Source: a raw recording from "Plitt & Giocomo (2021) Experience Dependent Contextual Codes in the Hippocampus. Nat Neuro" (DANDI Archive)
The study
Head-fixed mice run virtual-reality linear tracks whose appearance is blended between two extremes (morph 0 and 1), while hippocampal CA1 is imaged through an implanted cannula. Groups differ in which blends they saw in training; the study asks how prior experience shapes the way CA1 represents position and context.

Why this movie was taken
It is one excerpt of many sessions, not chosen for its content. Awake male mouse F1 (CaMKII-cre), frequent morph group (all blends equally often), runs for rewards. GCaMP6f in excitatory neurons of the CA1 pyramidal layer brightens as calcium rises. Left: fluorescence. Right: same field, rise above each pixel's clip median divided by local noise; fine speckle is noise. Clip 0-44.95 s, 140 frames, about 0.32 s apart, each averaging 5 raw frames, then smoothed over neighbouring frames, binned and rigidly aligned; brief events are blurred. Scale not recorded. Lap 64 (morph 0.75) 2.8-16.2 s; between laps until lap 65 (morph 0.5), 28.1 s to past the end. Reward 34.2 s (233 cm); licking 34.1-40.0 s; speed near zero about 34-40 s, otherwise running.

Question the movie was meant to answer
Which cells in the field become active, when, and does activity relate to track position, lap, running or reward?

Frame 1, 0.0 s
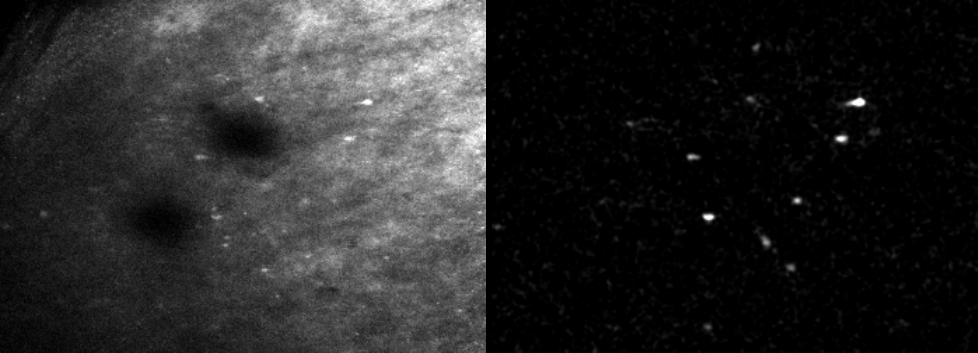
These are CA1 pyramidal neurons, the excitatory output cells of the hippocampus, packed in a thin layer. CA3 and entorhinal inputs drive them while local interneurons hold most of them silent. When a cell fires, calcium enters through voltage-gated channels and binds GCaMP6f, so its soma brightens quickly and fades over some hundreds of milliseconds; single spikes may go unseen. In other work, many CA1 cells fire in restricted parts of a track, as place cells, and some change their firing when the context changes (remapping). Here the test is whether activity follows position, the blended scene of each lap, running or reward.

At this moment the mouse is running between laps, and the network is sparsely active: roughly ten compact, soma-sized spots rise above their own baseline, while most of the layer stays quiet. The strongest cell has a tapering extension, possibly a proximal dendrite filling with calcium, though blurring or a neighbouring process could also produce it. The active cells are scattered rather than clustered, as is usual in CA1, where neighbours need not share tuning. The two dark patches are probably vessels or their shadows. Since no lap is under way, these cells may carry calcium from earlier firing or respond to the between-lap period; one frame cannot decide.

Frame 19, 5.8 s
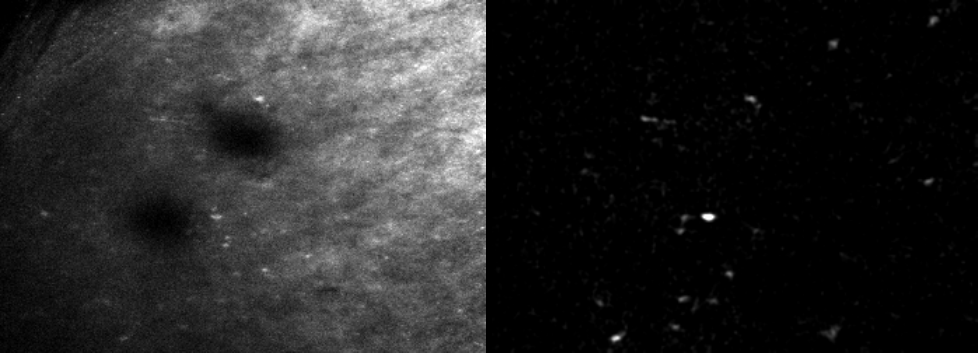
The active set of CA1 neurons turns over as the mouse passes from the between-lap period into lap 64, with different cells taking brief turns. The strongest early cell stays bright for about a second, then is lost. Two others brighten after the start, one peaking near 1 s and one near 2 s, so they were probably firing between laps rather than only carrying leftover calcium. Activity is sparsest as the lap begins. Then new cells light up: one beside the upper dark patch flashes near 3.9 s and is nearly gone a second later, while another peaks near 4.9 s and is fading now.

Such turn-taking fits place cells driven in sequence as the animal runs, but one pass cannot separate position from elapsed time or chance. The brightest cell now was also bright at the start and quiet in between. Its between-lap firing argues against a single field confined to the track; it could instead fire in several states or places.

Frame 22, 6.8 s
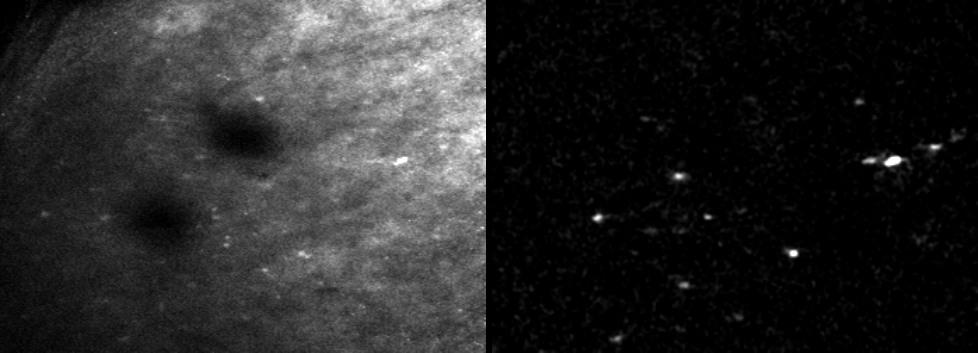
A second group of CA1 neurons takes over about 4 s into lap 64, while the cells that led at 5.8 s fall silent. The strongest newcomer, far from the dark patches, goes from barely detectable to the brightest cell in the field within about a second. It still brightens between successive frames, so it is probably firing a burst or train, with calcium entering faster than it is cleared; frame smoothing blurs the true onset. A smaller spot beside it rises in step, and could be its dendrite or a co-active neighbour.

At least four more scattered cells brighten from 6.1 to 6.5 s. One peaks near 6.5 s and is already fading, while the others are still rising. The previous leader dims over the same second, consistent with calcium clearance after firing stops.

The staggered handover fits successive place fields during running, but these cells need to repeat at the same position in lap 65 to support that.

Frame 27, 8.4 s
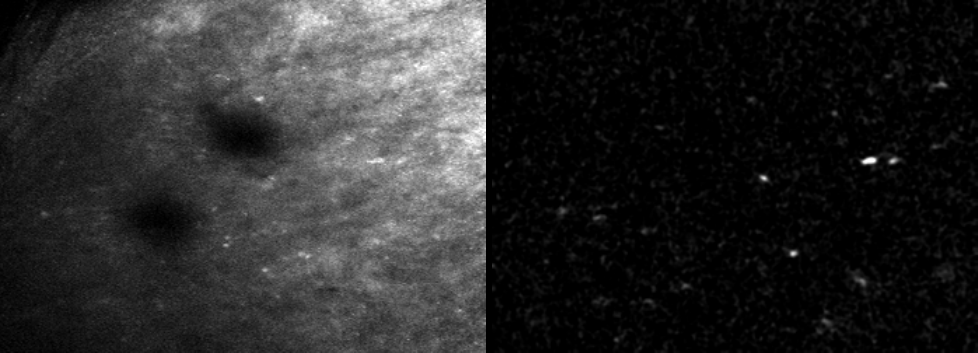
The second group of CA1 neurons now switches off in stages while a few others take over, 5 to 6 s into lap 64. The cell that led at 6.8 s holds its brightness to 7.1 s, then falls to under half of its peak rise, as expected once firing stops and calcium is pumped out. The spot beside it toward the dark patches keeps brightening as the leader fades, overtakes it around 7.8 to 8.1 s and still dominates. This opposite course argues against that spot being the leader's dendrite; it is more likely a neighbouring cell that fired later.

A further cell emerges near 7.4 s, peaks near 8.1 s and is starting to dim. Two cells nearer the dark patches fade early, whereas another compact cell stays bright for over a second before weakening, probably through continued firing.

Overlapping, differently timed transients fit adjacent place fields, and the two neighbours show that nearby cells can follow close on each other. Whether position sets that order remains untested.

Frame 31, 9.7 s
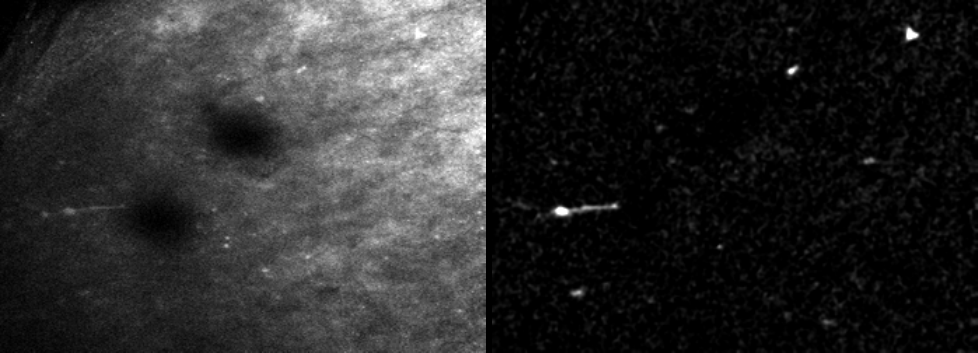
A third set of CA1 neurons takes over nearly 7 s into lap 64, as the pair that dominated at 8.4 s switches off. The earlier-firing partner is lost by 9.1 s, while its neighbour dims more slowly to a weak remnant, again in the order they lit up.

The most striking newcomer lies beside the lower dark patch: a bright swelling and a thin process running to the patch's edge. Both are faintly visible at 8.7 s and strengthen together, with no visible front moving along the process. That fits one neuron whose spikes invade a dendrite and open calcium channels along it, though the process could be an axon, and any spread would be too fast to resolve here.

A triangular cell and a smaller one, both far from this process, appear by 9.1 s and strengthen; another follows near 9.4 s. One brief responder has already come and gone. The turnover continues during running, but its link to position remains unproven.

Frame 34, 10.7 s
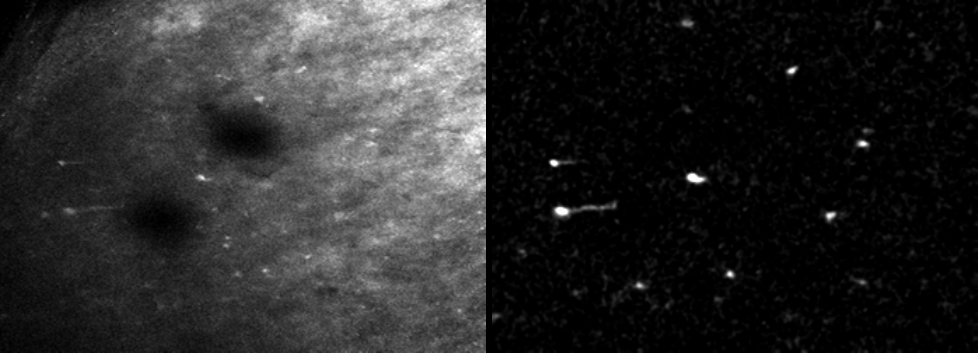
A fourth group of CA1 neurons comes on almost together about 7 to 8 s into lap 64, making this one of the busier moments of the lap. At least five scattered cells rise between 10.0 and 10.7 s. The strongest, between the two dark patches, is barely detectable at 10.0 s and still climbing now, so it is probably still firing. Another has levelled off or begun to dim since 10.3 s. The triangular cell fades within about 0.6 s. The neuron with the long process is still very bright but passed its peak at 10.0 s, and its process is already dimming faster than its soma.

A second neuron near that one now also lights a thin process, running almost parallel to it. Its body and process brighten in the same frame, at 10.0 s, so they rise together within the time resolution here. The shared direction suggests dendrites lying in an obliquely cut layer, though parallel axons remain possible.

Overlapping place fields could explain this cluster, as could a shared input or chance.

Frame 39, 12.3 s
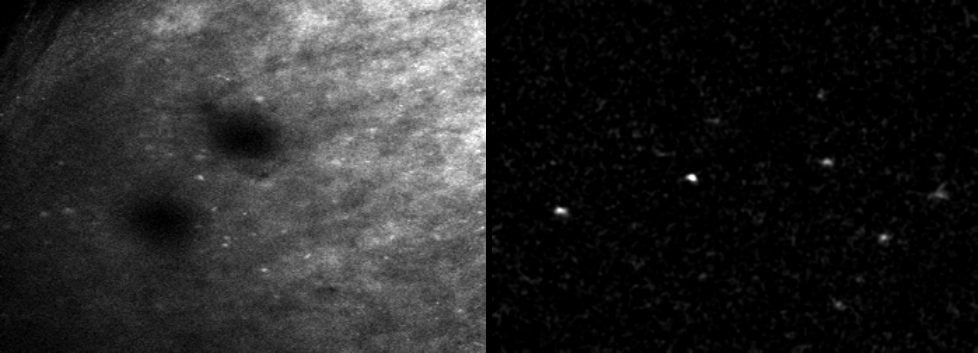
The fourth group of CA1 neurons switches off in stages over the next 1.6 s of running, leaving the field quieter about 9.5 s into lap 64. One cell is lost by 11.3 s and most others by 12.0 s. The cell between the dark patches and the neuron with the long process outlast them, but both are now weakening. Such different durations argue against one brief shared drive, although brighter cells also stay detectable longer.

Both thin processes disappear before their cell bodies. The longer one, fading since about 10 s, has lost its far end by 11.6 s and is gone by 12.3 s while its soma still glows. Relative to its own peak it falls to half in about 1.3 s, against 2.3 s for the soma, so weak signal alone does not explain the difference; faster calcium clearance in a thin dendrite, which has more membrane per volume, probably contributes. The second neuron's process and soma fall at similar rates, so there detection may explain the order.

Replacements are modest: two scattered cells appear by 12.0 s, with fainter candidates emerging by 12.3 s. Turnover continues, still untested against position.

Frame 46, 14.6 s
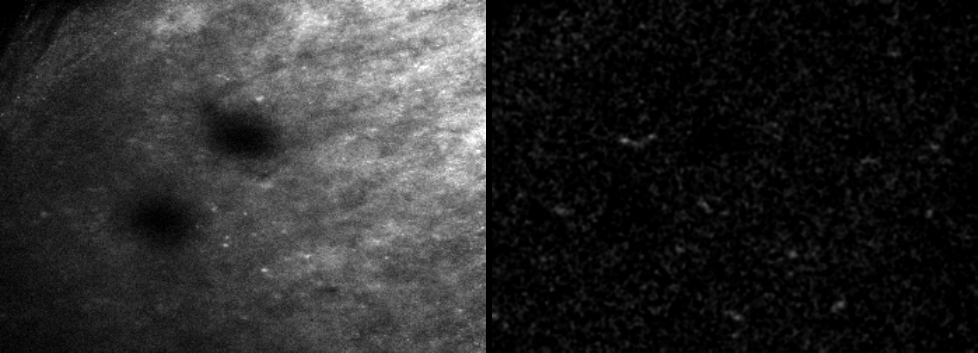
Two neighbouring CA1 neurons fire in quick succession about 10 to 11 s into lap 64, and then the field falls to its quietest state of the lap so far while the mouse still runs. The first is faint at 12.6 s and strong by 12.9 s, with a short thin tail, probably a dendrite. Its neighbour is barely visible then, but is the brighter by 13.6 s and outlasts it to 14.2 s. This offset favours two cells with closely spaced firing over one cell and its dendrite, like the earlier pair.

A small cluster farther along the same side peaks around 12.6 to 12.9 s, confirming one faint candidate from 12.3 s, then mostly fades by 13.6 s. By 14.6 s only weak signals remain, including a curved process beside the upper dark patch. The whole field is about 2% brighter than usual at this moment, which lifts the background speckle, so the lull is not due to lost signal.

The lull could mean few fields on this stretch of track, about 400 to 430 cm, or chance; running alone evidently does not keep these cells active.

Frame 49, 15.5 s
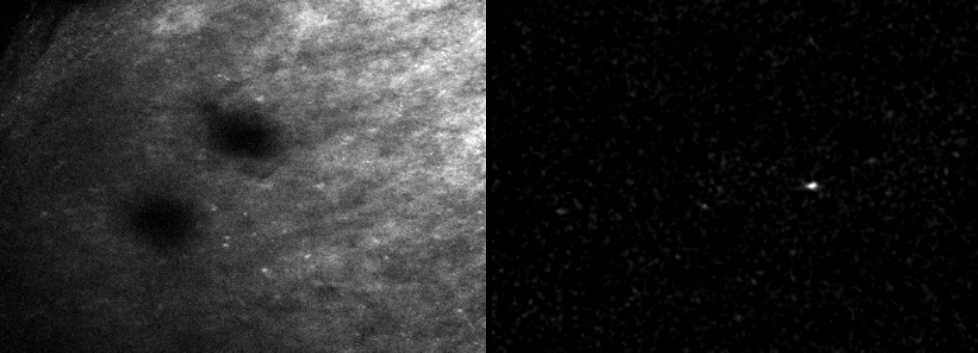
A single CA1 neuron breaks the lull about 12.7 s into lap 64, less than a second before the lap ends, while the rest of the layer stays nearly silent. It is almost absent at 14.9 s, faint at 15.2 s and by far the strongest cell at 15.5 s, so it has probably just fired a burst. The faint first sign may be partly smoothing from the next frame, making the true onset sharper than it looks.

The remaining weak signals die away separately: the curved process is largely lost by 14.9 s, and two other spots strengthen slightly then before fading.

No reward or licking occurs here, so neither explains the burst. A place field near the track's end, around 435 cm, would fit, as would anticipation of the lap's end or chance. The same cell also rose about a third as much around the start of this lap, near 2.6 s, so a single field at the end would not account for all its activity.

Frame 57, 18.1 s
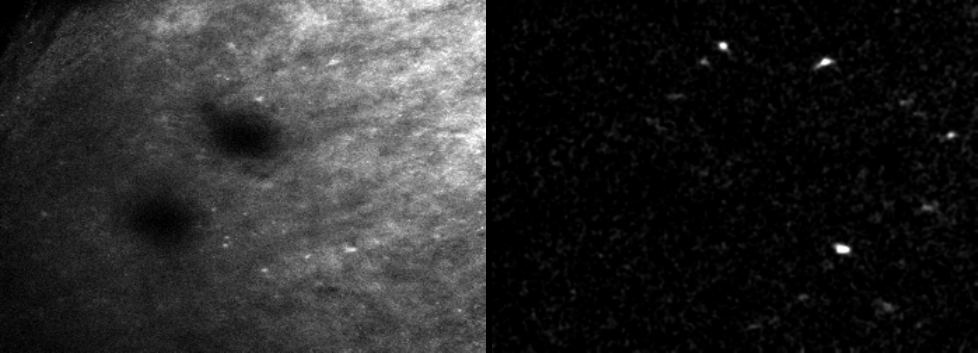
A new set of CA1 neurons switches on around the end of lap 64 (16.2 s), ending the lull. The late-lap cell stays bright until 16.5 s, just past the lap's end, then fades to a trace by 17.1 s as its calcium clears. At 16.5 s several signals have appeared close together. One goes from a diffuse patch to the strongest cell by 16.8 s, bright enough to stand out in the plain fluorescence. It peaks near 17.5 s and has since lost about a quarter of its rise, so its firing has probably slowed or stopped. Its two compact neighbours fade by 17.8 s. The haze around it also fades while the soma persists; it may be dendrites or surrounding neuropil.

A later group, far from this cluster and beyond the upper dark patch, appears by 17.8 s and is still strengthening.

The timing suggests some cells respond to leaving the track, though chance remains possible. Running continues, so stopping is not the cause. Lap 65 does not finish within the clip, so a lap-end response cannot be retested here.

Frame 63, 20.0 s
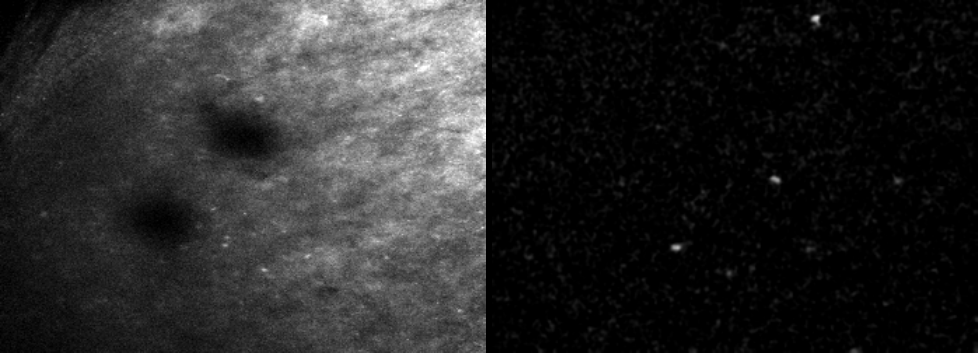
The CA1 neurons that came on around the end of lap 64 now switch off, while the mouse still runs between laps, and only a few others replace them. The strongest cell, already declining since about 17.5 s, is nearly lost by 19.7 s. The two cells beyond the upper dark patch peak later, around 18.4 to 18.8 s, then fade over the next second. A weaker scattered group on the far side from the dark patches, clearest at 18.4 to 18.8 s, also mostly fades. Firing has probably stopped in each cell at a slightly different time, leaving calcium to be cleared.

None of these cells stays on through the between-lap period, so they do not simply signal being off the track. They could mark the lap's end, time or distance since it, or nothing task-related.

A cell near the lower dark patch, with a short tail that may be a dendrite, appears by 19.4 s and is weakening by 20.0 s, as two others emerge. Turnover thus continues without a track scene under way.

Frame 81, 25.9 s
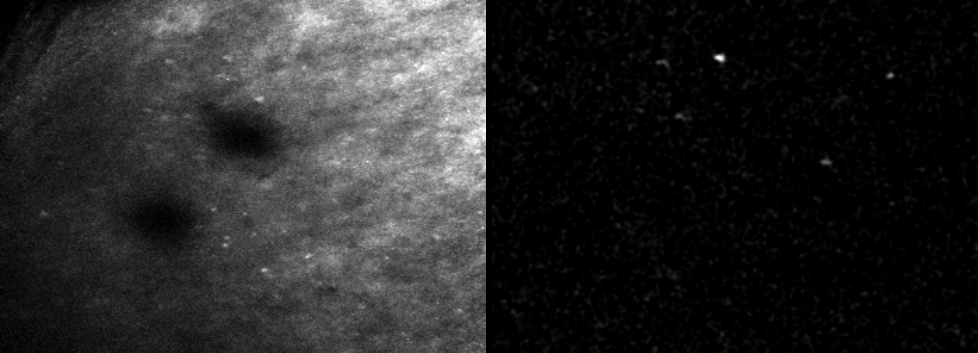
The CA1 neurons active after lap 64 finish firing, the layer falls nearly silent, and a different set then switches on, all while the mouse runs between laps. The cell farthest beyond the upper dark patch strengthens from 20.0 s, stays bright to 22.0 s and is lost by 23.0 s, probably a sustained train followed by calcium clearance. Two others take shorter turns: one far from the patches is strong at 21.0 s and one near the lower patch at 22.0 s.

By 23.9 s almost nothing is active. This second lull, with no track scene, weakens the idea that the lull late in lap 64 needs a stretch of track with few fields; sparse firing by chance could produce both.

At 24.9 s another neuron beyond the upper patch is very bright, and it is still bright now. Thin streaks near that patch appear with it and mostly fade; they may be dendrites or axons, though slight brain movement could mimic them. The onset precedes lap 65 by over 3 s, so the new scene cannot have triggered it.

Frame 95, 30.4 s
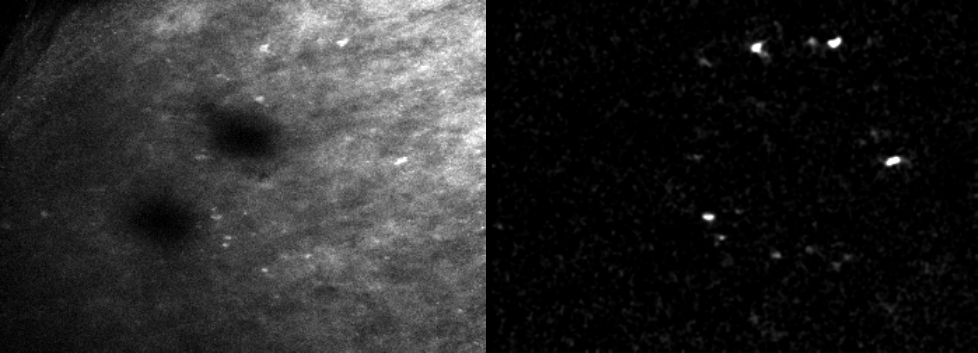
The CA1 layer falls quiet before lap 65, then strong cells switch on about 2 s into the lap, and most of them are neurons that fired early in lap 64. The cell that led at 25.9 s is only a trace by 26.5 s. Two faint cells near the upper dark patch appear by 27.5 s, before the lap. The start at 28.1 s brings no surge, only a few weak cells through 28.8 s.

By 29.8 s two cells well beyond the upper patch are active, one already strong. That cell comes on about 35 to 40 cm along the track, matching its lap 64 turn, which began near 40 cm; the other did not fire on lap 64. A smaller third is already lost. Two more, one beside the lower patch and one far from both, go from almost undetectable to very bright between 29.8 and 30.4 s, probably by firing bursts. The cell beside the lower patch again starts near 55 to 60 cm. The far cell starts there too, but on lap 64 it started near 155 cm.

Two repeats at the same place fit place fields that survive the change of blend; the third cell's earlier onset could be remapping or variable firing. Reward has not yet come, so it cannot explain them.

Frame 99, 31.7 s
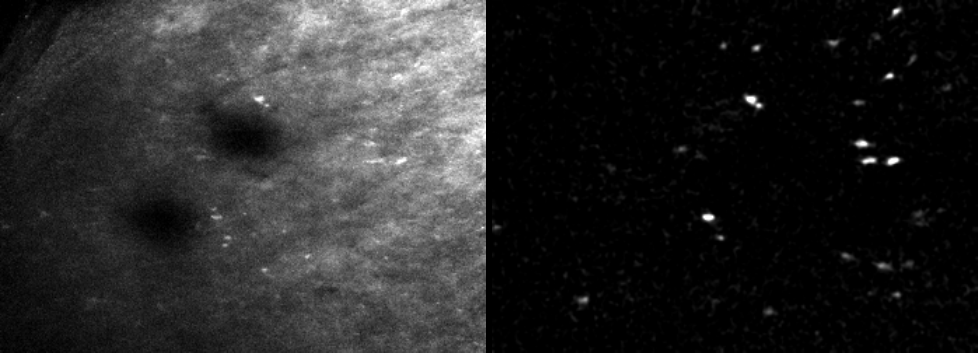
The active set of CA1 neurons grows and partly hands over about 2.5 to 3.6 s into lap 65. The two cells beyond the upper dark patch are still strong at 30.7 s, then weaken to faint remnants by 31.7 s, as expected once firing stops. The left-hand one loses its flanking extensions first; these may be proximal dendrites. The cell beside the lower patch and the far one stay bright for over a second, so they are probably still firing. The former again spans roughly 60 to 150 cm, as on lap 64.

Meanwhile a larger cell and a small spot next to it appear beside the upper patch at 30.7 s and strengthen together to 31.7 s. They could be one neuron and its dendrite, or two co-active cells. Two neighbours of the far cell emerge faintly by 31.0 s and are strong by 31.4 s, well after it, which favours separate neurons. Both were active on lap 64, but at about 245 and 325 cm, against about 145 cm now, so for them position alone does not set the firing. One of them followed the far cell on both laps. Several weaker, scattered cells also come on.

Reward and licking are over 2 s away, so neither triggered it.

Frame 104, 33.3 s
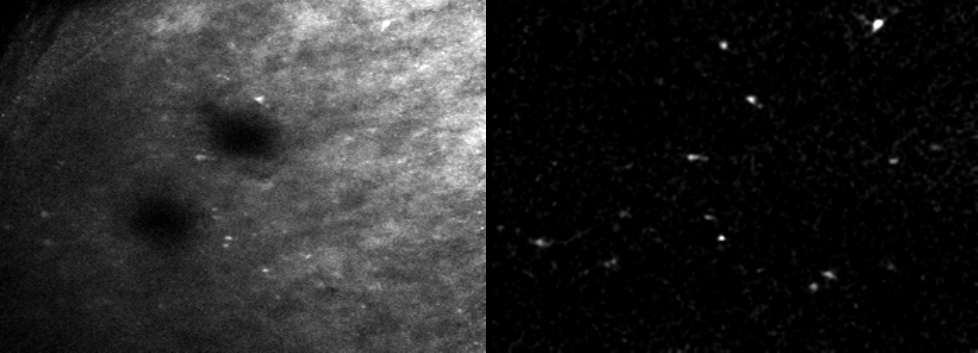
The early-lap CA1 group switches off in stages and a sparser, mostly different set takes over, about 4 to 5 s into lap 65. Of the three far neighbours, two fade by 33.0 s and the third holds to 32.7 s before dimming to a remnant, consistent with firing stopping at different times. One brief cell near them peaks at 32.0 to 32.3 s, about 165 cm, and is then lost; on lap 64 it also fired briefly near 170 cm. It was active at the lap's start and between laps too, so this is not its only field.

Two close pairs hand over: the small spot below the cell beside the lower patch persists as that cell fades, and a new cell beyond the upper patch, emerging at 32.3 s, becomes the brightest as the one beside it fades. These opposite courses favour separate neurons. The pair beside the upper patch dims together, so it could still be soma and dendrite.

A tailed cell between the patches strengthens from 32.3 s; by 33.3 s another shows a thin process toward the lower patch. It lies several soma widths from lap 64's long-process neuron, which stays silent, so it is a different cell. With reward under 1 s away, these newcomers could reflect position or approach, but not reward delivery or licking.

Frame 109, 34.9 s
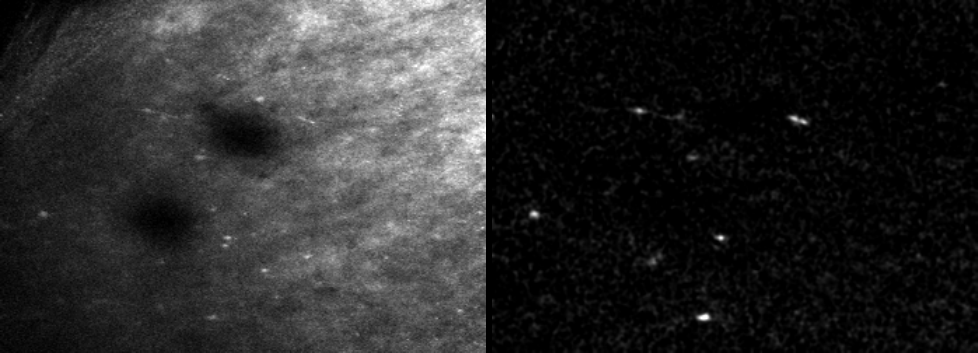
The CA1 neurons active on approach switch off as the mouse stops, licks and is rewarded, and a small new set replaces them. The brightest approach cell, beyond the upper dark patch, fades from 34.0 s and is lost by 34.6 s, while a brief responder on the same side peaks around 34.0 to 34.3 s. The neuron with the thin process loses the process first, then its soma by 34.3 s. The small spot beside the lower patch persists, so its activity outlasts the run-to-stop change.

One cell far below the lower patch appears at 34.3 s, about when reward comes, and is strong by 34.6 s. By 34.9 s three more are clear: one out beyond the lower patch, and two flanking the upper patch, one with thin processes on both sides, probably dendrites or axons.

On lap 64 the mouse ran past this same spot, 232 cm, at about 7.8 s without stopping or reward. The two outer cells stayed silent then and the two flanking cells rose only slightly, so location alone does not switch them on, though the blend also differs. Reward, licking and stopping coincide here, and one reward cannot separate them. In other work, some CA1 cells fire at fixed distances from reward (PMC12229899).

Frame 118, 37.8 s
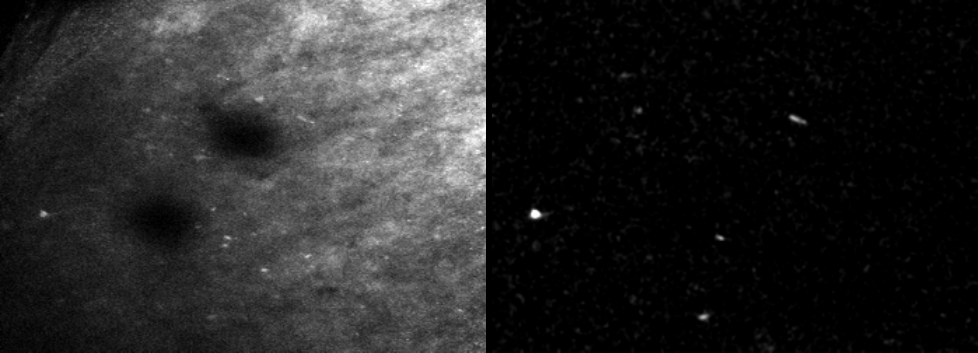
Turnover of active CA1 neurons slows while the mouse stands still and licks: new cells come on at under 2 per second, against about 5 while it ran this lap, and several active at reward stay on for 2 to 3 s or more. The outlying cell beyond the lower dark patch is strong by 35.6 s, dips near 37.0 s and climbs to a second peak now, so it is probably firing in repeated bursts. The elongated cell beside the upper patch peaks around 36.2 s, then declines. The cell far below rises in two steps to its own peak near 36.2 s and is under half of that by 37.5 s. Its small neighbour is on only from 35.6 to 36.2 s.

The cell with two processes loses them first, then dims to a trace. Such separate time courses argue against one common movement artefact.

Position is now fixed, so slower turnover fits place-driven firing, but reward, licking or immobility could also sustain these cells. The declines during continued licking suggest that neither location nor licking alone holds them on. In other work, CA1 fires brief synchronous bursts during rest, which this averaging would blur.

